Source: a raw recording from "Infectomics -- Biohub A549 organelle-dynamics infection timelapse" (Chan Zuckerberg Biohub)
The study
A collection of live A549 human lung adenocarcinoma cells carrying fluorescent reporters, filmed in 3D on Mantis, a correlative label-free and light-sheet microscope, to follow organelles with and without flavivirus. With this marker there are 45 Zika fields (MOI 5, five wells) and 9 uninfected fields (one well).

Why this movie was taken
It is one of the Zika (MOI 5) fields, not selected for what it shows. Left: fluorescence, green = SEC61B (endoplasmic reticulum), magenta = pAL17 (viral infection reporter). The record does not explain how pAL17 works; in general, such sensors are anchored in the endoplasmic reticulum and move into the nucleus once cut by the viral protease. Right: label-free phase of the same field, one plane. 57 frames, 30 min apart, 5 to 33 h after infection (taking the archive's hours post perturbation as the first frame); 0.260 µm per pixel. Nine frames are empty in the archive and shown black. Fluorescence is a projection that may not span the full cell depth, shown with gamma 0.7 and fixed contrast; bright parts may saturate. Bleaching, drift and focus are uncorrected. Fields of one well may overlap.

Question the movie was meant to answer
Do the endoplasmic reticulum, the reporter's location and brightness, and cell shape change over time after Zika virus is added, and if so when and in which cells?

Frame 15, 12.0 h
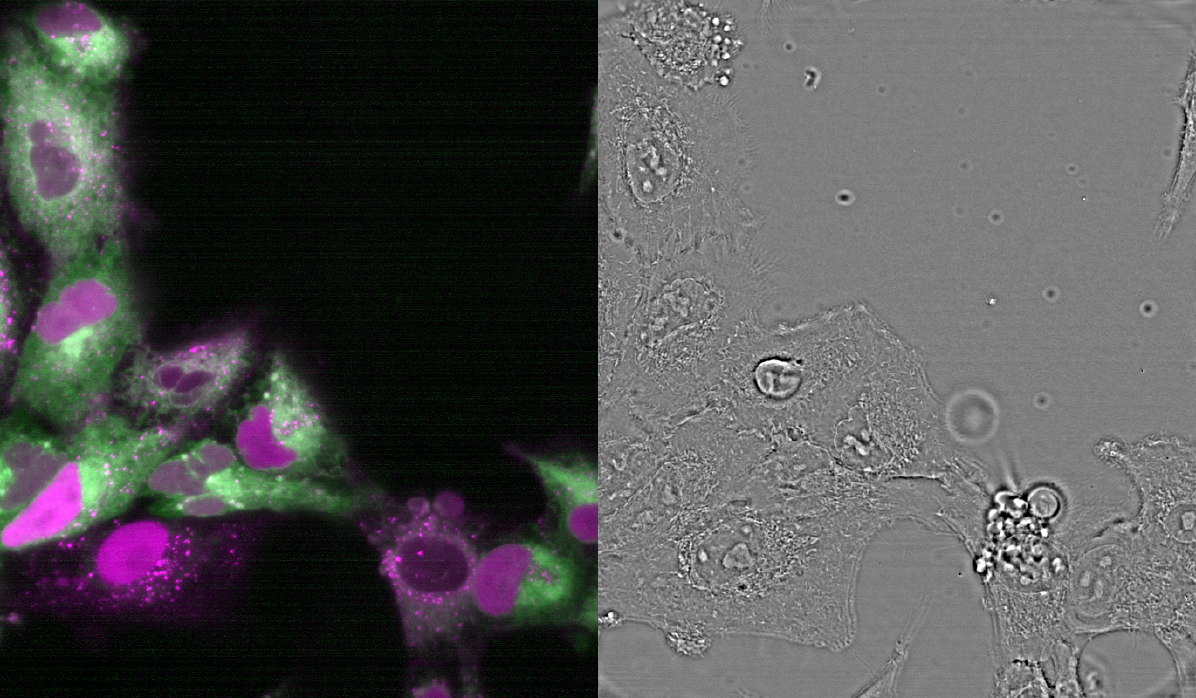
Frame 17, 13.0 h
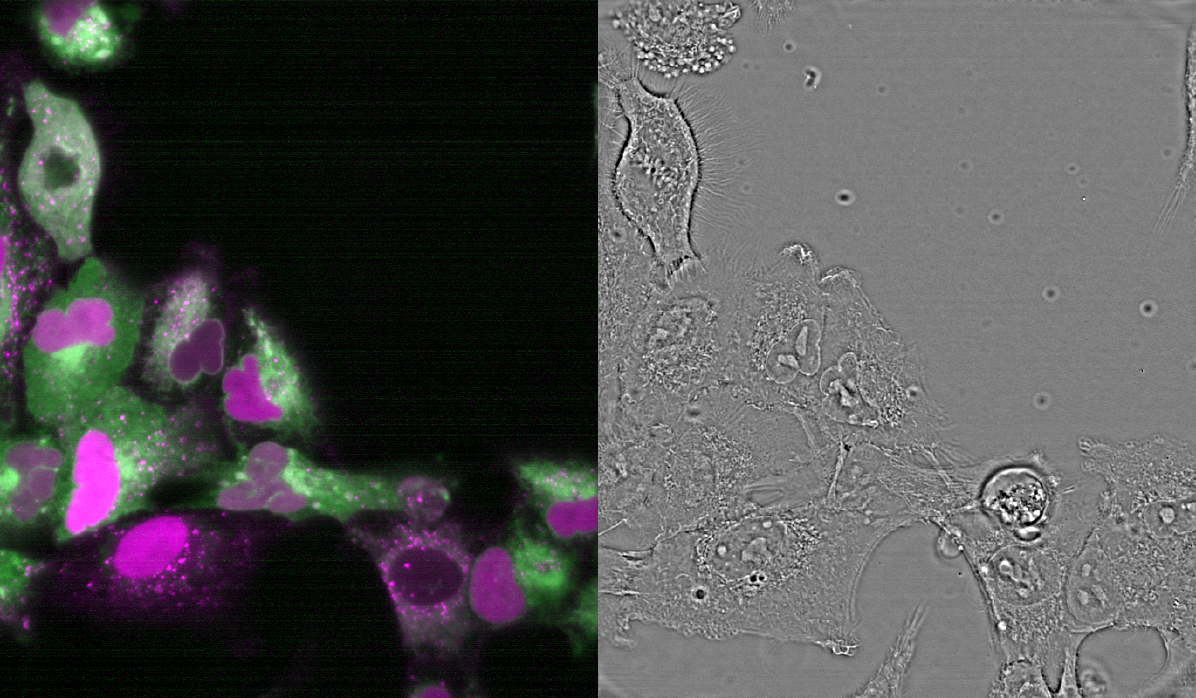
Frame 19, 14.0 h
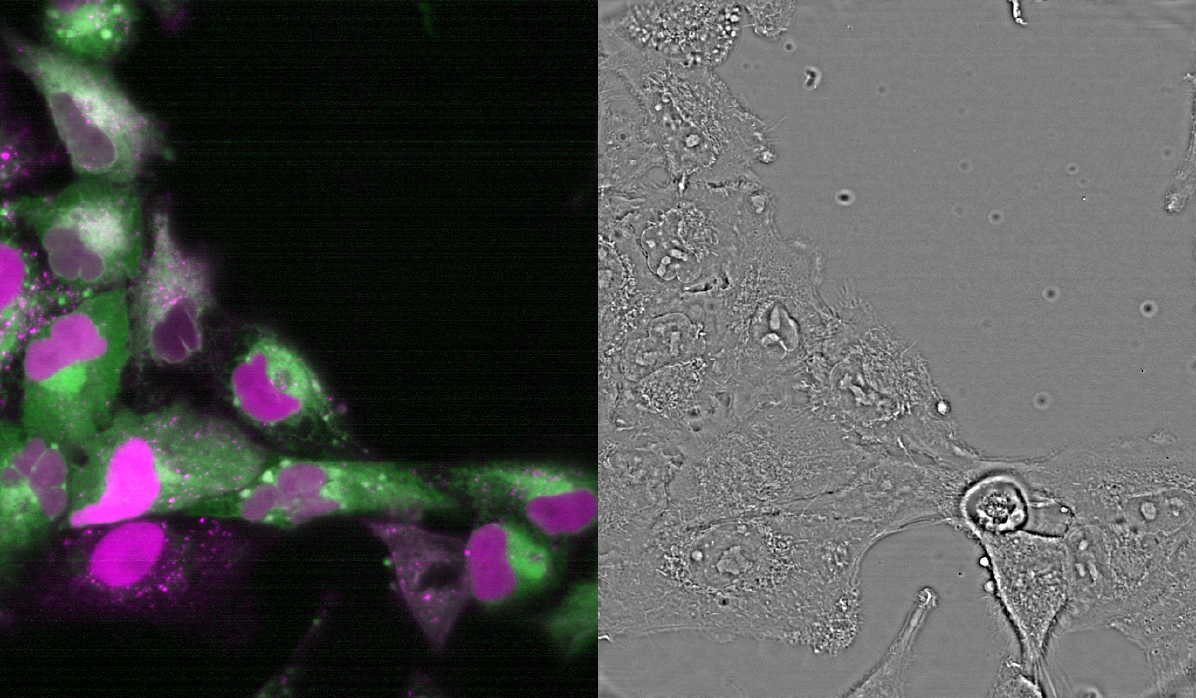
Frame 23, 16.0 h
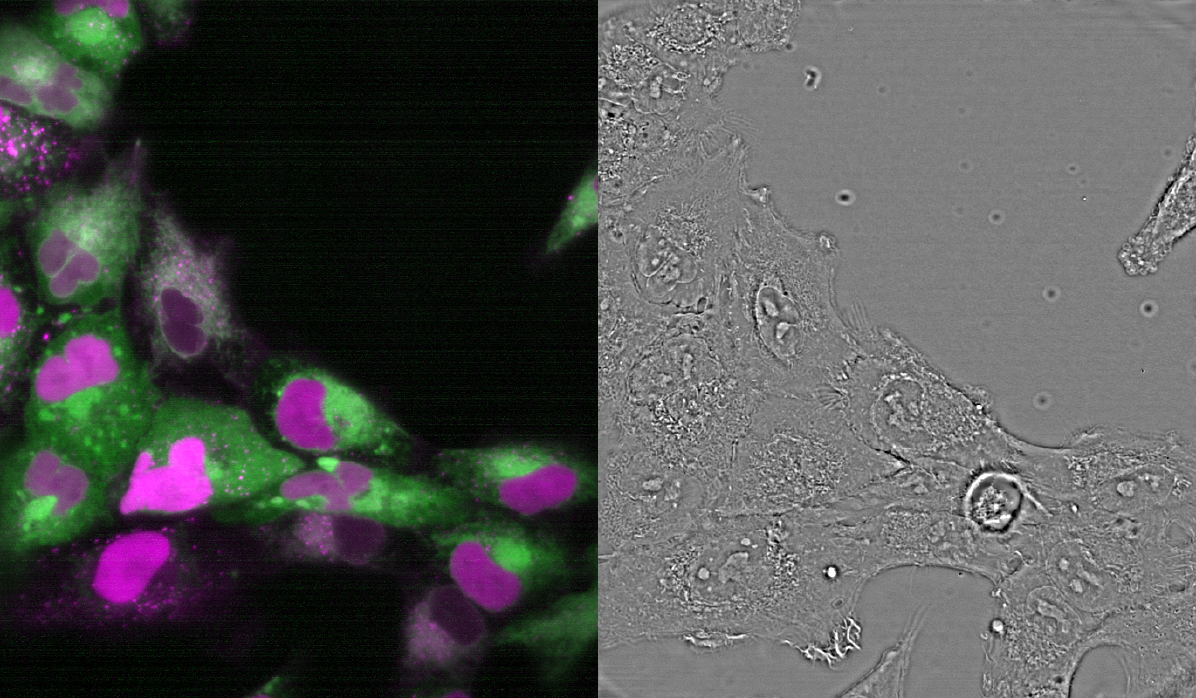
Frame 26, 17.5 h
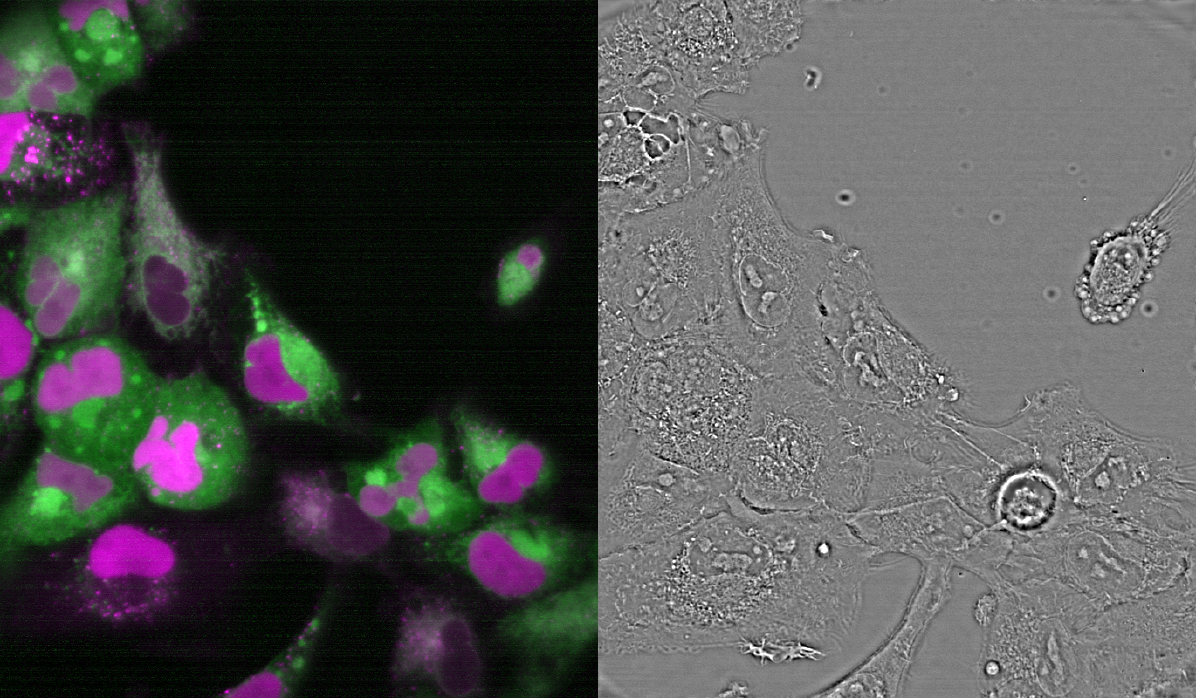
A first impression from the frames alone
One cell appears to build its compact SEC61B mass in steps: ring, filled mass, globules in the tail, rounded body denting the nucleus. The cell's nucleus is rich in pAL17 by 12 to 13 h. From about 13 to 14.5 h SEC61B forms a ring around a dim core beside it. The core closes by 16 h, globules bead the tapering tail at 17 to 17.5 h, and by 18.5 to 20 h the tail is withdrawn and SEC61B is a dense, smooth, rounded mass in a nuclear dent. The mass is still there at 33 h. In other work Zika gathers reticulum clusters beside the nucleus into replication compartments. A ring stage that fills in could mean reticulum first encircles the centrosome or Golgi and then replaces or covers it. That link between steps is inference, because individual globules cannot be followed at half-hour sampling.

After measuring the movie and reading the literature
Ring of reticulum becomes solid in Zika-infected cell
In one Zika-infected lung cell, and by eye in four others of about eight followed, the cell's membrane network first surrounds a small dark centre beside the nucleus and hours later is a smooth solid clump without that hole.

The tests that would settle this could not be run: there is no centrosome, Golgi or viral label, and no 3D stack. What follows is shape over time.

The reader saw something real but put some steps in the wrong order. The target cell has strong nuclear pAL17, meaning the reporter has moved as expected for infection. Beside its notched nucleus, SEC61B-labelled reticulum surrounds a dim core. The ring is measurable by 11.5 h, earlier than claimed, and still dark-centred at 16-17 h, later than claimed; core intensity is 0.52-0.64 of the rim. Two mid-sequence points failed the closed-rim test and two fell on the nuclear edge. The core then lies at one pole and is not seen from 18 h. By 18.5-20 h the interior is smooth, with variation about half its earlier value, while area stays at 109-149 square micrometres throughout. The mass consolidates; it does not grow. Beads in the tip are already bright at 12 h and persist to 20 h, and the nuclear notch comes first. pAL17 puncta disappear from the mass, but they also fade in uninfected cells, so I draw nothing from that.

By eye, 5 of about 8 ringed cells with a followable fate became solid, in all four Zika movies opened. The exceptions matter: in well B2 two cells kept a hole and one broke into globules. No cell viewed in the uninfected well made the dense mass, but small dark holes occur there and my hole detector could not separate conditions. A hole alone is not a sign of virus.

The likeliest reading is a Zika replication compartment around the centrosome and Golgi. In fixed cells these are mostly toroidal, some spherical, dent the nucleus, hold the centrosome in the core, and become spherical without centrosomes (PMC8699624). An NS3-driven version with an off-centre centrosome is mostly solid. Live imaging has shown reticulum clusters converging beside the nucleus, and in A549 replication vesicles gather at the centrosome. What remains as new is the order in one living cell: torus first, solid later.

How the core is lost is untested. It shifts to the edge clearly in the target only; in the B2 cell it fades near the centre. The projection could have produced the loss: a core that tilts out of depth, or is covered, as the cell turns would look the same, and the target does turn at 16-18 h. The archived 3D stack would decide. The record has no paper and reports no result.

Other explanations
1. Projection or focus: the core leaves the projected depth or is covered as the cell turns. For: the target repolarises at 16-18 h just as the core reaches the edge; the projection may not span the cell; no 3D stack. Against: interior texture smooths together with loss of the core, and four other cells show the same order. About 30% as main reason the hole vanishes.
2. Ordinary Golgi/centrosome hole unrelated to infection. For: small holes occur in uninfected cells and the hole detector did not separate conditions (0-5 per frame in both). Against: no ring-to-dense-mass change seen in controls. About 20% for the ring; under 5% for the whole sequence.
3. Aggresome-like collection at the centrosome, reported with Zika in A549 (PMC13288479). Compatible with the leading explanation, not exclusive.
4. Organised smooth reticulum from SEC61B overexpression. For: very smooth masses and globules. Against: SEC61B-bright uninfected cells do not show them in the frames viewed. About 10% alone; may exaggerate smoothness.
5. The reader's stepwise build (ring, filling, then globules): not supported; globules are present by 12 h and area does not grow.

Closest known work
Nearest: PMC8699624 (opened). Zika viroplasm in SNB19 cells is toroidal in 60% and spherical in 19% of infected cells at 24 h, beside a bean-shaped nucleus, centrosome and microtubules in the core; without centrosomes all are spherical. Same: ring, dent, approximate timing. Differs: shapes scored in fixed cells, torus treated as a mature form. Left as new: only the torus-to-solid order within one living cell.
PMC13517270 (opened): MR766 compartments toroidal 96% of the time; NS3 alone makes mostly spherical ones with an off-centre centrosome; only MR766 of the viruses compared consistently made tori. Fixed cells.
PMC10754076 (opened): live HeLa imaging from 16 h; reticulum clusters grow, merge and converge beside the nucleus. Same: live formation of a paranuclear mass with peripheral clusters. Differs: no ring that fills in the passages read.
PMC13288479 (opened): Zika and West Nile in A549; replication vesicles and modified reticulum cluster at the centrosome in a vimentin cage. Same cell line; no ring-to-solid time course in the passages read.
PMC9640912 (opened): live dengue protease reporter with reticulum marker; perinuclear reticulum brightens. No ring described in the passages read.
PMC7708840 (not opened; abstract): dense tubular matrices in central reticulum in Zika infection.

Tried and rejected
Two automatic hole detectors. The first missed the target ring, so its result does not count. The second found it at 11.5, 12.5 and 16 h, missed 13.5 and 16.5 h, and fired at similar rates in controls: no ring frequency is given, and this counts against the hole as a viral sign.
First hole tracking often fell into the nucleus; replaced by a check. A check's 'hole' column sometimes marks gaps at the tail and is not used.
Compact-mass counter: false positives in controls (2-10 per frame), per frame not per cell; only the rise is used.
Globule counts include neighbours; only positions assignable to the target are cited.
Puncta clearing as an infection effect: dropped, because puncta also fade in uninfected cells.
Saturation: few green pixels saturate in the left panel in frames 15-31 (207-225 at f15-16, 0-72 after), so the smooth late mass is not clipping.
Not run: 3D stack, label-free check of the core, per-cell blinded scoring of rings.

